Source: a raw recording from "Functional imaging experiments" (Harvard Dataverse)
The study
27 tethered flies, each expressing GCaMP6s and tdTomato in one mushroom body output neuron type (MBON03, MBON04 or MBON22), were imaged by two-photon microscopy in five 5-minute trials: alone, before, during, and 1 h and 2 h after a second fly entered.

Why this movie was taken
It is one recording of many, made to compare activity across social epochs; this fly's alone trial is its control. It shows epoch 4, with the second fly in the arena for 1 h. The adult female is head-fixed on an air-supported ball and inferred to be single-housed. One plane of MBON03 (MBON-beta'2mp) neurites is shown three ways: top, GCaMP6s (green, calcium); middle, dF/F, black (0 or less) to pale yellow (2 or more), relative to each pixel's 20th percentile, with dim pixels damped; bottom, tdTomato (magenta, calcium-insensitive). 300 frames, 1 s apart, each averaging 8 raw frames; 0.311 µm/pixel. No timed stimulus; walking and encounters are not shown. Images are aligned and smoothed, with edges filled by reflection; focal drift, deformation and bleaching are uncorrected. The authors excluded the first minute because laser onset appeared to affect fluorescence.

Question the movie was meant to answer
How does MBON03 calcium behave over five minutes in this social epoch, and are any changes shared with tdTomato?

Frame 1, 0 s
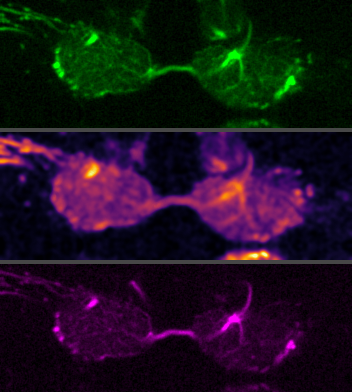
MBON03 is a mushroom body output neuron type that, from other work, is glutamatergic and collects Kenyon cell input in the β'2mp compartment, where dopamine can adjust synaptic strength. Calcium entering its neurites during synaptic drive and spiking brightens GCaMP6s, while tdTomato marks the same neurites regardless of calcium. The recording asks whether these cells hold a tonic level, fluctuate or drift after an hour with a second fly. Any social effect would need comparison with this fly's other epochs.

In this plane, MBON03 neurites form two fine, netlike arbors on either side of the midline, joined by a commissural process. Thicker branches enter the arbors, and bright swellings line their outer edges. I cannot assign dendrite or axon terminal from this view alone.

The neurites begin well above their own 20th percentile: dF/F is moderately raised across both arbors and the commissure, and higher in the thick branches. Such broad elevation could mean high calcium, but laser onset, later bleaching or focal drift could produce it too. tdTomato shows matching anatomy, so raw brightness partly reflects neurite thickness and expression; only its time course can test for shared change. The very high strip below one arbor is suspect because it lies in the reflected edge.

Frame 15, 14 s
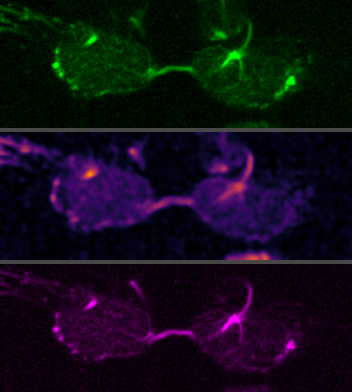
GCaMP6s falls across both arbors over these 14 s, so MBON03 calcium may be falling, but a response to laser onset is at least as likely. In the fine meshwork GCaMP6s drops by about a third on both sides, while tdTomato in the same neurites dims by less than a tenth, so focus and tdTomato bleaching explain little of it. The fall is gradual and outlasts the decay of one brief GCaMP6s transient. However, this fly's alone, before and 2 h recordings also start high and fall within their first 20 to 30 s, with or without a second fly. A repeatable start-up effect fits that better than a chance weakening of Kenyon cell drive. The light could excite the fly or its neurons, or change GCaMP6s itself; the movie cannot separate these, and this lies in the authors' excluded minute.

Around 7 s, different branches and edge swellings come into view in both GCaMP6s and tdTomato, then the original anatomy returns by 9 s. That patchy dF/F flare is brain movement through the focal plane, not a calcium burst. The thick branches and commissure still stand above the meshwork at 14 s, but small focus shifts affect them strongly, so they do not prove compartment-specific calcium.

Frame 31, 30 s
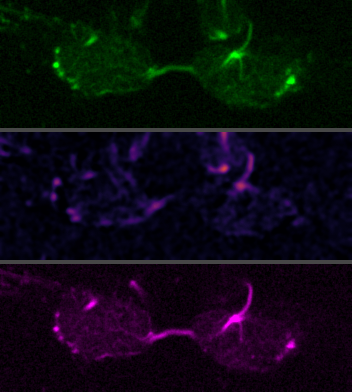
MBON03 calcium probably falls close to its low reference level in both arbors by 27 to 30 s, but not as one smooth decline. After the brain shifts at 19 s, when different branches and swellings appear in both GCaMP6s and tdTomato, dF/F at 22 s is diffusely higher through both meshworks and the commissure than at 17 s, with no comparable rise in tdTomato. It then drops within about 5 s.

This bilateral rebound suggests fluctuating drive, perhaps Kenyon cell input tied to movement. It revises my earlier picture of a gradual fall and is hard to explain by bleaching or laser-onset decay alone, though residual focus change could contribute at 22 s.

By 30 s, dF/F has nearly vanished from most of the commissure and much of the meshwork, while tdTomato there is almost unchanged, so the neurites remain in view. The surviving streaks and thick-branch signal may reflect slight focal offset. All of this still falls within the excluded minute.

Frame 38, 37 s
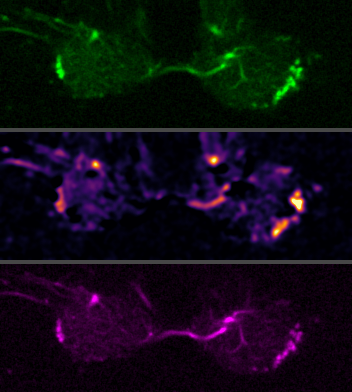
MBON03 calcium stays low for most of this interval, with a small rise in both arbors by 37 s. The brightest events, at 32 and 37 s, are not mainly calcium bursts. Each time the brain moves to nearly the same deeper or shallower plane. The long commissural branch and rows of lateral swellings brighten in tdTomato as well as GCaMP6s, while the curved thick branch drops out. By 34 s the original anatomy and low dF/F are back. Such repeatable excursions probably come from a body movement, such as a proboscis, gut or leg effort, which cannot be seen here.

The nearly identical planes at 32 and 37 s allow a fairer comparison. Between them, meshwork GCaMP6s is higher at 37 s by about 23% in the arbor opposite the thick forked branch and 16% in the forked-branch arbor, while tdTomato differs by no more than about 3%. Renewed synaptic drive reaching both sides is therefore plausible, and it appears during the second excursion but not the first. The change is small and still within the excluded minute.

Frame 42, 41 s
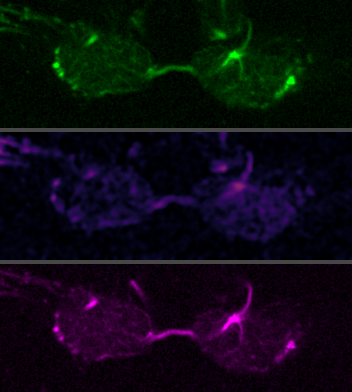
MBON03 calcium continues its modest rise in both arbors to a peak around 38 to 39 s, then starts to ebb. As the brain returns from its 37 s excursion, diffuse dF/F fills both meshworks and the commissure. The 38 s plane is still intermediate, but by 39 s the thick forked branch is back and tdTomato stays nearly steady through 41 s. Over those matched frames, GCaMP6s dF/F fades most in the arbor opposite that branch, while the forked-branch arbor keeps more signal. The bilateral rise already visible at 37 s therefore survives the return to the usual plane, which favours a real calcium change.

A fall over two to three seconds fits a brief bout of synaptic input followed by calcium clearance and slow GCaMP6s decay. The rise resembles the rebound after the 19 s shift, so movement-related Kenyon cell input or arousal may contribute. However, the 32 s excursion was followed by low dF/F, so movement does not reliably predict it. Residual focus settling could still explain part of this small change.

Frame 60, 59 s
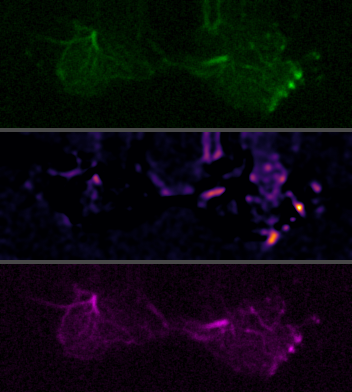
MBON03 calcium finishes falling by 44 s, and both arbors then sit near their low reference level at 44, 47, 50 and 56 s. Diffuse dF/F disappears from the meshworks, including the forked-branch arbor that had kept more signal at 41 s, while tdTomato barely changes in the same anatomy. These matched planes are the clearest evidence so far that the rise around 38 to 41 s was a brief, bilateral calcium event. Its loss within about 3 s fits synaptic drive ending, with calcium clearance and GCaMP6s decay following. Low dF/F need not mean silence, since steady firing could continue at this baseline.

The brain moves at 53 s, yet calcium is low at 56 s, which weakens any simple link between movement and rebound. At 59 s it shifts much further: tdTomato loses the commissure and forked branch and gains other neurites, including those under the strong dF/F patches. Calcium cannot be judged in that frame.

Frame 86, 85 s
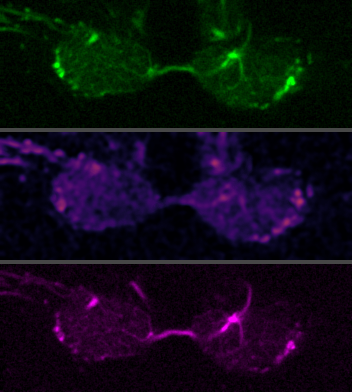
MBON03 calcium rises in both arbors between 83 and 85 s, together with a large brain shift, after staying at its lowest level from 63 to 81 s. The brain starts to move at 82 s, is farthest out of plane around 83 to 84 s, when tdTomato loses the forked branch, and is back by 85 s. The bright swellings and commissural streak during the shift are focal. Yet meshwork GCaMP6s relative to tdTomato climbs through it, from baseline at 82 s to about 50% above baseline at 85 s, when the usual anatomy is back. This is the clearest calcium event so far. It lies beyond the excluded minute, so laser onset is an unlikely cause, and neither bleaching nor focus would leave GCaMP6s selectively raised after the return.

The broad bilateral pattern suggests shared excitation, probably from Kenyon cells, with calcium entering throughout the fine neurites as the cells depolarise or spike. As around 38 s, the rise accompanies a displacement, so one behaviour or arousal change may both move the brain and recruit MBON03. The still larger 59 s shift was followed by low calcium, so brain movement alone is not sufficient.

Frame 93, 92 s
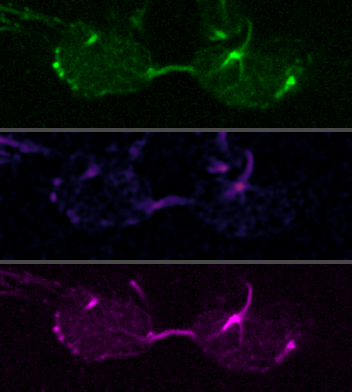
MBON03 calcium climbs further to a peak around 86 to 88 s, then falls quickly in both arbors, losing about half of the rise by 90 to 91 s. GCaMP6s dF/F strengthens together through both meshworks, the commissure and the lateral fibres, while tdTomato changes by under a tenth. The planes at 88 and 92 s are nearly identical, and between them meshwork GCaMP6s falls by about a third against 3 to 5% for tdTomato, so a calcium fall explains it better than focus.

The event lasts several seconds, too long for one brief GCaMP6s transient, so excitation, probably from Kenyon cells, was likely sustained. The fast fall suggests that this drive dropped abruptly, leaving calcium clearance and sensor decay; active inhibition is possible but untested. The return is incomplete: at 92 s both meshworks still hold about a quarter to a third of the rise above their 63 to 81 s level, so weak drive may persist.

The commissure's brightest stretch switches ends between 90 and 92 s as the plane shifts slightly, so it is not evidence of calcium travelling between arbors.

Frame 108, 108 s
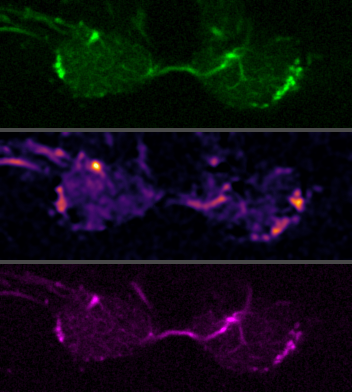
MBON03 calcium stays modestly above its 63 to 81 s level through most of this interval, with small bilateral rises near 96 and 103 s, then climbs more strongly from 107 s. Relative to tdTomato, meshwork GCaMP6s sits about 20% above that earlier level in the troughs at 92 to 95 s and 105 to 106 s, and about 40% above it at 96 to 97 s and at 103 s. The fill at 98 s is the tail of the first of these rises. The 86 to 88 s peak may therefore have opened a weakly active period, with fluctuating Kenyon cell drive, rather than a lone burst.

The brain moves slightly at 103 s, returns by 105 s and moves further by 107 to 108 s. The strongest dF/F at 108 s marks edge swellings, lateral fibres and the extended commissural branch, which tdTomato also reveals as the curved thick branch fades; these are newly focused neurites, not localised calcium bursts. Diffuse dF/F, however, rises in both meshworks without matching tdTomato brightening, reaching about 60% above the 63 to 81 s level, so a genuine calcium rise probably accompanies this movement.

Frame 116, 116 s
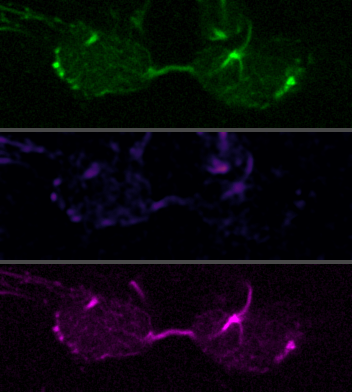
MBON03 calcium stays raised in both arbors from 109 to 113 s, then falls by 116 s to the modestly raised level that preceded the event. GCaMP6s dF/F fills both meshworks and the commissure, while tdTomato changes little in the fine neurites. The planes at 111 and 116 s look alike, as do those at 113 and 115 s. Between 111 and 116 s meshwork GCaMP6s drops by nearly 30% on both sides with tdTomato unchanged, so focus cannot explain most of it. The diffuse rise at 108 s thus continues after the brain's return, which supports real calcium there, whereas the bright swellings and commissural branch were focal.

Like the 83 to 90 s event, this one lasts several seconds and ends within about 3 s, suggesting that shared, sustained drive, probably from Kenyon cells, was reduced. The dip at 112 s, seen in both arbors with steady tdTomato, may reflect uneven drive. Here the rise accompanies brain movement, as around 38 and 83 s, so behaviour or arousal may sometimes recruit MBON03, but other shifts brought no such rise.

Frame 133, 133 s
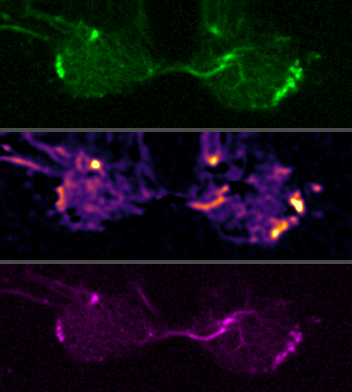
MBON03 calcium rises again in both arbors at 117 to 118 s, a second or two after the previous event ended, and ebbs in two steps to a low level by 125 s, where it stays through 130 s. At 118 to 119 s GCaMP6s dF/F fills both meshworks and the commissure, while tdTomato keeps almost the same anatomy and brightness as at 116 s, so focus is an unlikely cause. By 121 to 122 s the arbor opposite the forked branch is mostly low while the forked-branch meshwork keeps more signal, and at 123 s both refill weakly before falling together. This weaker, double event fits short returns of shared drive, probably from Kenyon cells, with input or clearance differing a little between sides.

At 131 to 133 s the brain shifts, bringing the extended commissural branch and edge swellings into view in both markers. Both meshworks also gain strong diffuse dF/F by 133 s without matching tdTomato brightening, as at 108 s. A large calcium rise therefore probably accompanies this movement, although the swellings and commissural streak are focal.

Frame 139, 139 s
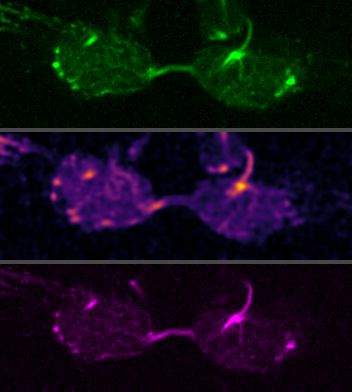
MBON03 calcium stays raised in both arbors throughout this interval, sagging slightly to 136 s and peaking again at 137 to 139 s as the brain returns from its displaced position. Relative to tdTomato, meshwork GCaMP6s at 133 s is already about as far above baseline as at 138 s in the arbor opposite the forked branch, and nearly so in the other. Calcium therefore rose with the displacement, not on its release. From 133 to 136 s it fades modestly, mainly in the arbor opposite the forked branch, so the drive may come in two waves. Once the usual anatomy is back, GCaMP6s dF/F fills both meshworks and the commissure almost evenly, while tdTomato in the fine neurites hardly changes. That confirms a real rise, as around 38 and 83 s. Shared Kenyon cell excitation, perhaps linked to the same behaviour or arousal that moved the brain, could depolarise the neurites on both sides.

By 139 s, the forked-branch arbor's meshwork is slightly weaker than at 138 s, but a small focus change prevents calling this decay. The brighter thick branch partly reflects its return to focus, as tdTomato also shows.

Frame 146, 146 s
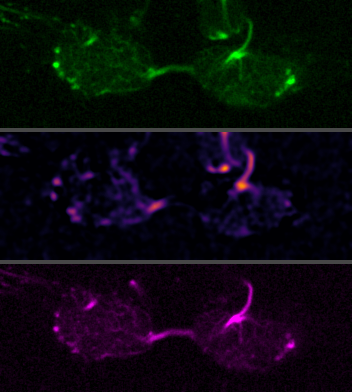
MBON03 calcium drains from both arbors through this interval, more gradually than in most earlier events. GCaMP6s dF/F is still high at 141 s and fades steadily from both meshworks and the commissure together, reaching half of the 138 s rise only at 145 to 146 s. About a third of the rise in the meshworks remains at 146 s. tdTomato in the fine neurites changes little, so focus cannot explain most of the loss.

The event began with the displacement at 133 s and outlasted the brain's return, which fits sustained shared excitation, probably from Kenyon cells. The slow fall suggests that this drive tapered rather than stopped abruptly, because calcium clearance and GCaMP6s decay ended the 88 and 113 s events faster.

The thick curved branch and one end of the commissure stay bright in dF/F as the meshwork empties. The curved branch also sharpens in tdTomato, by about a quarter between 141 and 146 s, so part of its signal is focal. Its GCaMP6s remains high even relative to tdTomato, however, so some calcium probably lingers there too.

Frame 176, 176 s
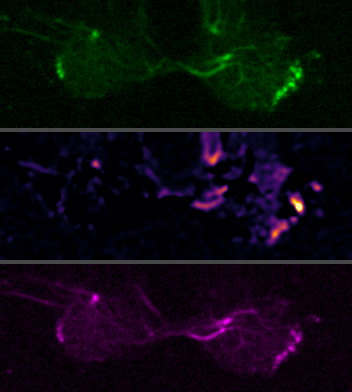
MBON03 calcium keeps draining after the event that peaked at 138 s, reaching its low level in both arbors by 157 to 160 s, then rises modestly in both from about 163 s. Between 146 and 156 s meshwork GCaMP6s falls by about a fifth while tdTomato falls by 7 to 8%, which fits slow clearance or fading residual drive. The curved thick branch also dims over this time, but its tdTomato drops by about a quarter, so much of that change is focal and only part is lingering calcium.

A large brain shift at 158 to 161 s, nearly as far as at 59 s, occurs with calcium at its lowest. Afterwards, in the usual plane, GCaMP6s climbs through both meshworks and the commissure to about 40% above the low level at 167 to 172 s, while tdTomato is almost unchanged. This suggests modest shared excitation, probably from Kenyon cells, well below earlier peaks and building slowly after the displacement. It has mostly faded by 175 s.

By 176 s the brain has shifted far again: tdTomato loses the forked branch and gains the extended commissural branch. The bright swellings and one-sided dF/F there cannot be read as asymmetric calcium.

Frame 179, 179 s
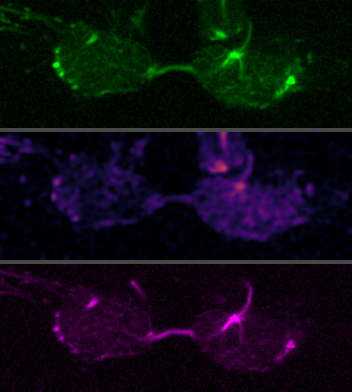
MBON03 calcium probably rises in both arbors as the brain returns from its displaced position. At 176 and 177 s the neurites are still out of their usual plane, so the bright swellings and commissural streak remain focal. By 178 s tdTomato shows the forked branch and commissure again, but GCaMP6s dF/F is weak and mostly confined to the forked-branch arbor. One second later it fills that arbor, the commissure and, more faintly, the opposite meshwork, while tdTomato in the fine neurites hardly brightens.

Renewed shared excitation, probably from Kenyon cells, fits this onset. The low signal opposite the forked branch at 178 s agrees with the 171 s rise having lapsed. A rise around a displacement recalls 38, 83 and 133 s, so a common behaviour or arousal change may cause both movement and drive, though the large 59 s shift was followed by low calcium. Small focal settling could exaggerate the thick branch and the difference between arbors.

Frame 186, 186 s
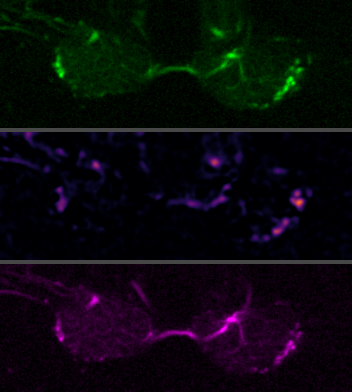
MBON03 calcium climbs to a bilateral peak at about 181 s, then falls steeply by 183 s and is near its low reference level in both meshworks by 184 to 185 s. GCaMP6s dF/F rises and drains while tdTomato keeps almost the same anatomy and brightness, confirming the rise suspected at 179 s. Several seconds of shared excitation, probably from Kenyon cells, followed by its withdrawal would fit.

The arbors are not perfectly matched: the forked-branch side leads at 179 s, yet its meshwork is the emptier one at 183 s. Input or clearance may differ slightly between sides, and focal settling alone explains this reversal poorly. The thick forked branch brightens with the event but dims more slowly than the meshwork, probably because its larger volume clears calcium more slowly.

At 186 s the brain shifts, and the edge swellings and commissural branch sharpen in both markers. Both meshworks stay low, so this movement brings no immediate calcium rise.

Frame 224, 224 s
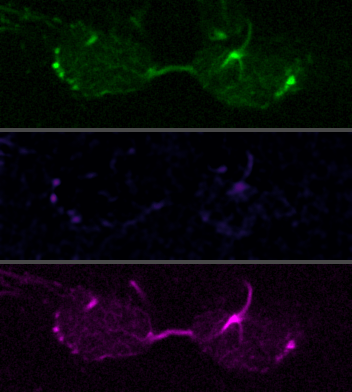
MBON03 calcium stays low through 194 s, then rises in both arbors, more on the forked-branch side, to a peak near 203 s and declines only slowly to a low level by about 230 s. A large brain shift at 192 to 194 s occurs with calcium still low. After the brain's return, GCaMP6s relative to tdTomato is already up by 196 s, by about 30% in the forked-branch arbor and half that opposite. A second shift at 198 to 200 s follows, with bright swellings and commissural branch that are focal. In the usual plane at 203 s, dF/F fills the forked-branch arbor and, more faintly, the opposite meshwork: about 60% and 40% above the low level. Calcium therefore rose between the two displacements and continued through the second.

From 205 to 221 s both arbors keep a modest, fluctuating signal, with tdTomato nearly constant, and the forked-branch side stays higher. By 224 s the meshworks are close to empty in dF/F. This plateau of about 20 s looks different from the brief earlier collapses and suggests weak, continuing drive, perhaps from Kenyon cells, that tapers gradually. A further brain shift at 220 s brings no new rise.

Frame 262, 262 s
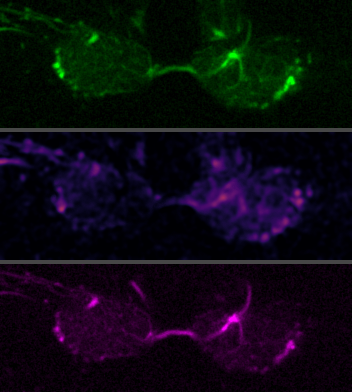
MBON03 calcium falls to a very low level in both arbors by 230 s, then shows a staggered bilateral rise: the forked-branch arbor peaks at 236 s and the opposite one at 239 s. A large brain shift at 234 to 235 s precedes it, as around 83 s. Once the usual anatomy is back at 236 s, GCaMP6s dF/F fills the forked-branch arbor strongly and the opposite meshwork only faintly. By 239 to 240 s the pattern has reversed, with tdTomato nearly constant, so focus cannot explain the change of sides.

The brain is displaced again at 243 to 245 s, so the bright swellings and commissural streak are focal. A smaller rise then fills both meshworks about equally by 250 s and is gone by 255 s; only the arbor opposite the forked branch flickers at 257 s.

At 261 to 262 s, with another shift, the forked-branch arbor fills again, about as strongly as at 236 s, while the opposite one lags. tdTomato brightens little in the meshwork, so much of the rise is probably calcium. From other work, each hemisphere has one MBON03 cell, whose dendrite lies in the opposite hemisphere [PMC4273437], so Kenyon cell drive could reach the two cells at different times.

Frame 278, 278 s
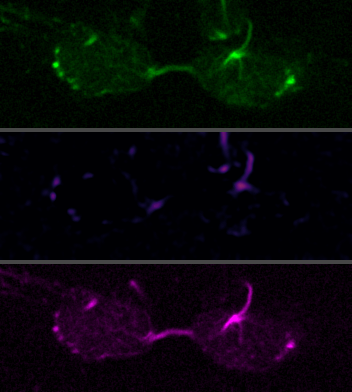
MBON03 calcium builds from a one-sided rise into a strong bilateral event by 265 s, peaks through 267 s, then drains slowly to near its low level by 278 s. GCaMP6s dF/F fills the forked-branch arbor first, then the commissure and opposite meshwork, which peaks last at 267 s. tdTomato changes little apart from a brief brain shift at 264 s. The one-sided signal at 262 s was therefore probably the leading edge of a staggered bilateral response, as at 236 to 239 s, not drive confined to one hemisphere. Kenyon cell input may have reached one side earlier, or excitation may have passed between sides; this timing cannot separate them.

Nearly identical planes at 273 and 278 s show meshwork GCaMP6s falling by about a fifth against 5% for tdTomato, so calcium fell. Half of the rise is lost by 273 s and three quarters by 278 s, slower than the 2 to 3 s collapses after 88 and 181 s, perhaps because drive tapered. The thick forked branch is still bright at 273 s but weaker at 278 s, again suggesting slower clearance there, although some focal offset probably remains.

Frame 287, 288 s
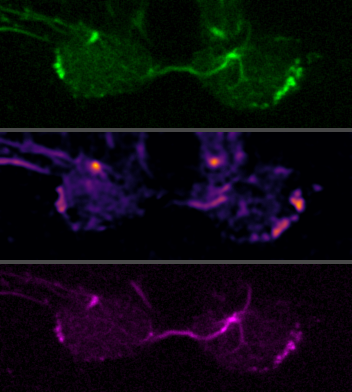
MBON03 calcium reaches one of its lowest levels by 284 s, then rises again in both arbors as the brain shifts. Between 279 and 281 s the curved thick branch loses dF/F, but its tdTomato drops by about a quarter over the same two seconds, so most of that change is focal; little calcium was left there to clear.

The brain shifts at 285 s, bringing the edge swellings and extended commissural branch into focus, while both meshworks are still low. Meshwork GCaMP6s relative to tdTomato then climbs in both arbors by 286 s and further by 288 s. dF/F shows the forked-branch arbor filling first, but part of that order comes from the displaced plane, in which faint rises opposite it fall below their usual reference. Any lead here is slight, so this event adds little to the evidence for a side difference seen at 236 and 262 s. Calcium therefore probably rose within a second or two of displacement, as around 83 and 133 s, consistent with a behaviour or arousal change recruiting Kenyon cell drive, though other shifts lacked this. The bright swellings and lateral fibres remain partly focal.

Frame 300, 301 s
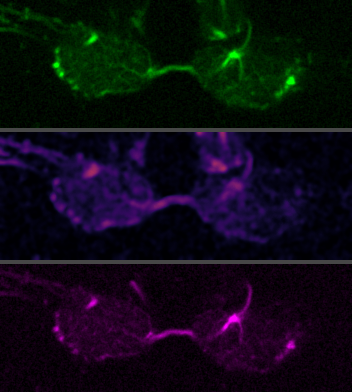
MBON03 calcium keeps building after the 286 to 288 s rise, peaks at 293 to 294 s, and has drained only partly when the recording ends. Once the brain returns by 290 s, GCaMP6s dF/F fills both meshworks and the commissure. It then strengthens to 294 s, most in the forked-branch arbor and its thick branch, while tdTomato hardly changes, which suggests sustained shared excitation, probably from Kenyon cells. The brain shifts again from 295 to 298 s, making the bright swellings and commissural streak largely focal. In similar planes, 301 s is dimmer than 294 s, especially in the forked-branch arbor, so calcium fell, but about two thirds of the rise remains.

Over five minutes, MBON03 shows recurrent, mostly bilateral calcium events lasting seconds, with returns to a low level and no clear lasting tonic shift. tdTomato shares the displacement-related swellings and branches, and a slow dimming of about a quarter from start to end, but not most diffuse rises. Linking these events to the second fly needs behaviour and the other epochs.

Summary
MBON03 neurons collect Kenyon cell input in the β'2mp compartment and, from other work, release glutamate. Excitation admits calcium, which GCaMP6s reports; tdTomato marks the same neurites regardless of calcium. GCaMP6s began high at 0 s and fell to a low level by about 30 s, within the excluded minute. The same opening fall appears in this fly's alone, before and 2 h recordings, so laser onset is a likely cause. A small bilateral rise followed at 37 to 41 s.

After a steady low from 63 to 81 s, both arbors and the commissure filled with calcium repeatedly, peaking near 88, 111 to 113, 118, 133 to 138, 181, 267 and 293 s. Weaker rises came near 96, 103, 168 to 172, 203, 236 to 239 and 250 s. The events lasted seconds. Half of the rise was lost within 2 to 3 s after the 88 and 181 s peaks but took 6 to 8 s after 138 and 267 s, probably as shared Kenyon cell drive stopped or tapered. Between events from 92 to about 155 s calcium stayed slightly above the earlier low, and it returned fully near 160, 193 and 231 s. Low calcium need not mean silence. The brain also moved repeatedly through the focal plane, most at 59, 83, 159, 176, 193 and 234 s, exposing different branches.

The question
The movie answers this partly. MBON03 calcium is episodic and mostly bilateral, with low periods between events and no clear lasting tonic shift. Matched planes at 88 and 92 s, 111 and 116 s, 113 and 115 s, and 273 and 278 s show GCaMP6s falling by a fifth to a third while tdTomato changes by 5% or less. Two kinds of change are shared with tdTomato: the displacement-related swellings and commissural branches, which are largely focal, and a slow dimming of about a quarter from 0 to 301 s, probably bleaching or focal drift. That dimming accounts for much of the higher GCaMP6s at 0 s than at 301 s. This fly's alone, before and 2 h recordings also show recurrent bilateral fluctuations, so these are not specific to an hour with a second fly. Whether their size or rate depends on social context needs a formal comparison, across flies and with behaviour.

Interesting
1. The forked-branch arbor led the rises near 179, 236 and 262 s, by about 1 to 3 s, whereas the arbors rose together near 85 and 107 s and almost together at 286 s. Input timing or sensitivity may sometimes differ between the two cells. Confidence is low to moderate, because focus and resting brightness differ between sides. Faster volumetric imaging of both arbors, across flies and with tdTomato correction, would test whether the order is consistent.

2. Calcium rises accompanied or followed brain displacements near 37, 83, 107, 133, 176, 198, 234, 261 and 285 s, more than expected if the calcium trace is shifted in time. They did not follow displacements at 45, 53, 59, 186 or 220 s, and the same test found no link in the alone, before or 2 h recordings. A particular behaviour or arousal state may recruit MBON03, rather than movement itself. Confidence is low to moderate. Aligning calcium to ball rotation, proboscis video and encounters, against shuffled times, would test it.

3. The thick forked branch kept more of its rise than the meshwork around 183 and 273 s, even relative to tdTomato. A larger volume relative to membrane area could slow calcium clearance there. Its later dimming at 279 to 281 s was mostly focal. Confidence is moderate to low. Evoking brief MBON03 activity and comparing decay with branch diameter in focus-tracked volumes would test it.

